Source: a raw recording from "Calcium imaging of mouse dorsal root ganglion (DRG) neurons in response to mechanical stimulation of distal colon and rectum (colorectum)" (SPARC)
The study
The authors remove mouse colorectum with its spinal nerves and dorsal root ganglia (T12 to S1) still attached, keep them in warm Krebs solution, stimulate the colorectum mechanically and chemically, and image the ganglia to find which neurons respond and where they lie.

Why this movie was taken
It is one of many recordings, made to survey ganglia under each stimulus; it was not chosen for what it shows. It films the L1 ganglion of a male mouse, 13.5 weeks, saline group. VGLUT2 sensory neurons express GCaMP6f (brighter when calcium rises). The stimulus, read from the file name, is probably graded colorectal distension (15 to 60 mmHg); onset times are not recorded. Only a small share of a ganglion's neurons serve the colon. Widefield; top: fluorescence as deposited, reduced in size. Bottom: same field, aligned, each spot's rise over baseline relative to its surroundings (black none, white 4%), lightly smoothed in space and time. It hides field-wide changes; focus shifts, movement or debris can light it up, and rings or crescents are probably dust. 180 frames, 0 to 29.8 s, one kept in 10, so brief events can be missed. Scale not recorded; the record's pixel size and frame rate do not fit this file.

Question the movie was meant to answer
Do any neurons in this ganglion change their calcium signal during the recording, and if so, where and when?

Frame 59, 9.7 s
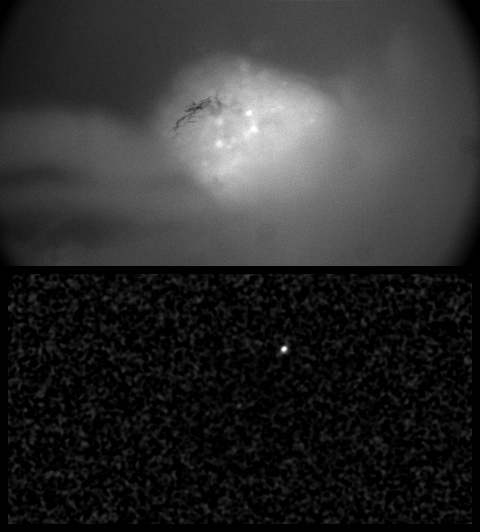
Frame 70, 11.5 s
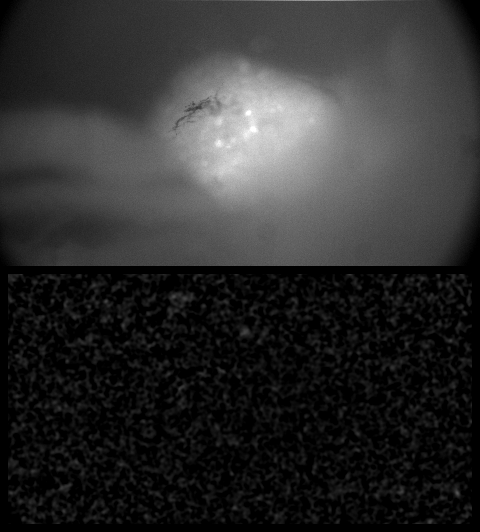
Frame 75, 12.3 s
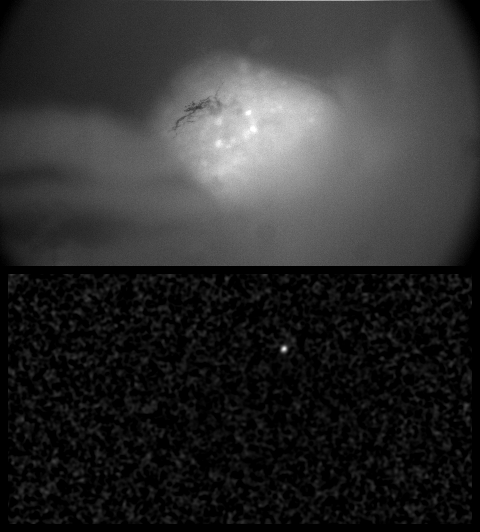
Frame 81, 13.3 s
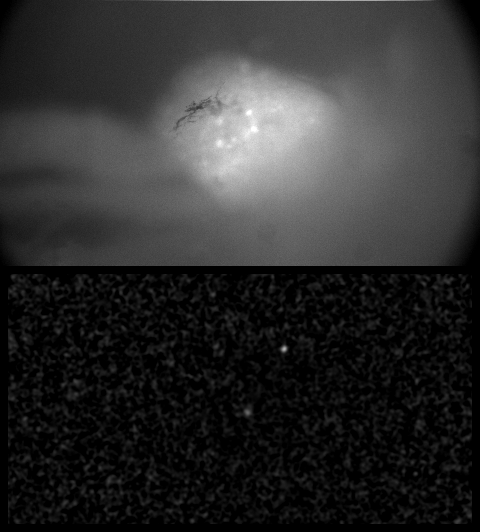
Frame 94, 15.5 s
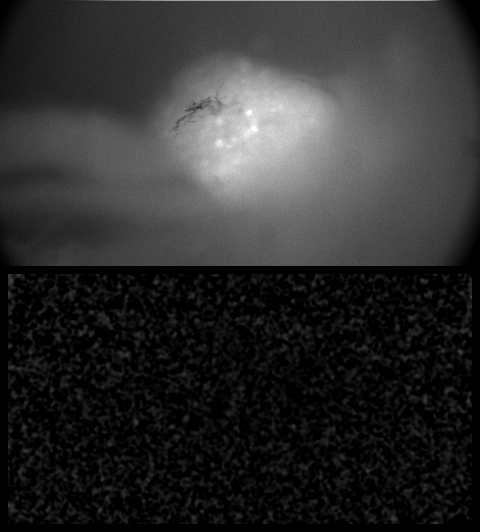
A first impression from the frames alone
A marginal neuron fires a run of bursts that ignores the ganglion's held pulls. Seen: a compact, fixed focus reaches about 6 to 7% over its surroundings, with rises near 9.0, 10.3, 11.8 and 13.8 s, a near-baseline gap around 11.3 to 11.7 s, and loss by about 15.5 s. It starts about 2.5 s into one pull, restarts between pulls, ends while the second pull is still held, and does not answer the third and largest pull. Established: GCaMP6f somatic transients of this length usually need several spikes. Inference: if the pulls mark distension steps, this is not graded pressure coding. Spontaneous bursting, a colonic contraction or a non-colonic afferent would fit better. It is the clearest cell in the movie and could be miscounted as distension-responsive in a survey that lacks onset times.

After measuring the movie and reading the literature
Sensory neuron fires out of step with distension
One nerve cell in a mouse spinal ganglion gave a single six-second run of calcium pulses that began late in one apparent pressure step, restarted before the next and was absent during the strongest, which does not look like simple pressure coding, though the cause is untested.

Untested first: there is no pressure log, unstimulated recording, nerve cut or gut video, and the one test of step locking available is weak and leans towards the steps. The cause is therefore inferred.

What is seen is one cell in one movie. A compact spot at the ganglion's upper right margin rises 8.3 to 8.7% over its surroundings, against a quiet SD of 0.48% and a largest value of 3.59% among 800 random spots. It begins at 8.66 s, peaks near 9.5, 10.3, 12.8 and 14.15 s, touches baseline at 11.3 to 11.65 s and is over by 15.65 s. It is present in unaligned raw frames and in each half of the kept frames.

The ganglion gives a stimulus clock. It is displaced at 6.1-10.8, 12.45-17.3 and 18.9-23.8 s, with a small release at 4.33 s. Holds of about 4.8 s every 6.4 s match the published four 5-s steps, and the second distension movie shows the same rhythm about 2.3 s later. I infer that the reader's three pulls are steps two to four.

On that clock the cell is silent at step one, starts almost 3 s into step two, restarts 0.67 s before step three in 10 of 10 analysis choices, stops within it and ignores step four. That fits none of the paper's classes. Yet 28 of its 34 active frames lie inside steps, which cover 63% of the movie (p=0.09 for correlation), so evoked activity is not excluded. Three of its rises reach 3% within one 0.167 s interval, the size of the paper's transient criterion, so it could be counted; I did not show that the authors did.

Other counts: of 6 active spots in this movie, 0 are active in step four, 2 fire only after it and 2 fire only within one earlier step. The target is quiet in 3 of 3 other movies of the ganglion, of which one shares its layer label. One other neuron fires irregularly in 3 of 3 of those movies, including before and between steps in the distension movie.

The best reading is ongoing firing of a neuron of unknown target, about 60%. The nearest paper opened, PMC11017743, finds 8 to 10% of control L4 neurons spontaneously active; what remains is one L1 example beside a distension protocol. A step-evoked contraction stays possible. 'Bursts' is unproven, since single-spike transients here exceed 3.5% and last 1.31 s at 0.5 Hz. It is a clean, ordinary caution about false positives.

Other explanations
1. Colonic afferent driven by a contraction or other gut motion evoked by step two (about 20%). For: activity lies mid-protocol and 82% of active frames are inside steps. Against: no ganglion movement at the 11.8 s restart; no repeat in the second distension movie, although that has another layer label. Whether contraction was blocked during recording was not established; the 2019 paper's dissecting Krebs held nifedipine, but its recording Krebs was not read in full.
2. High-threshold afferent with late, adapting or depressed responses (about 12%). For: silent at step one, active in steps two and three, which is how the class begins. Against: restarts before step three and silent at step four, while the class responds at 30, 45 and 60 mmHg.
3. Ectopic discharge from dissection or traction (about 7%, untestable here). For: cut roots, stretched nerve. Against: silent in the largest pull.
4. Artefact (about 1%). Against: fixed centroid, steady focus, amplitude above all 800 random spots, present in unaligned raw frames.

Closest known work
Nearest: PMC11017743 (opened in part). In vivo GCaMP6s of L4 DRG; 10.2% of neurons in control mice and 7.9% in saline controls spontaneously active. Same: ongoing DRG calcium activity without inflammation. Differs: level, anaesthetised animal, somatic target. Left as new: only one L1 example in a colorectum-attached preparation, timed against inferred distension steps.
PMC7991386 (opened): same preparation and protocol; evoked classes only in the parts read.
PMC6513768 (opened in part): same method in L5-S1, transients matched to recorded spikes; evoked cells.
PMC5298880 (opened in part): irregular spontaneous multiunit firing in 24 of 28 isolated human rectal nerves; other species, no single somata.
PMC3791392 (opened in part): ongoing calcium discharge in mouse colon endings under maintained stretch; stretch-activated.
PMC6971316 (opened in part): mouse splanchnic baseline firing, subtracted from distension responses; multiunit.

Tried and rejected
Could processing have made it? The signal is in the top panel without alignment or smoothing, for 5 of 5 region choices, and in each half of the kept frames taken separately, so alignment, projection of the rise map and temporal smoothing did not produce it. Keeping one frame in 10 (about 6 per second) can hide brief events and blurs spike counts; the recording also starts after the inferred first onset. Particle drift, focus and chance noise were rejected.
Measurements against my reading: 82% of the target's active frames inside steps against 63% coverage; step correlation r=0.19, p=0.09. Spot (103,220) fires only in step one (17 of 17 active frames) and (146,247) only in step three (5 of 5). The second neuron (131,184) correlates weakly with steps in the main movie (maximum 2.3%, r=0.15, p=0.03), as does (146,247) in the other distension movie (maximum 1.5%, r=0.16, p=0.02); both are small and uncorrected for twelve comparisons. In that movie 72% of the second neuron's active frames lie inside steps against 64% coverage, declining over the steps (22, 14, 3, 2 frames).
Positive control: in the T12 movie the method found step-linked signals of about 5% at (259,250), but they move with the tissue, so no confirmed step-coding neuron was recovered. An earlier T12 run read only half a side-by-side layout and is discarded. The L5 movie has an 8% cell at (83,355), untested against steps. Weak plateaus during the largest pulls were treated as movement residue.

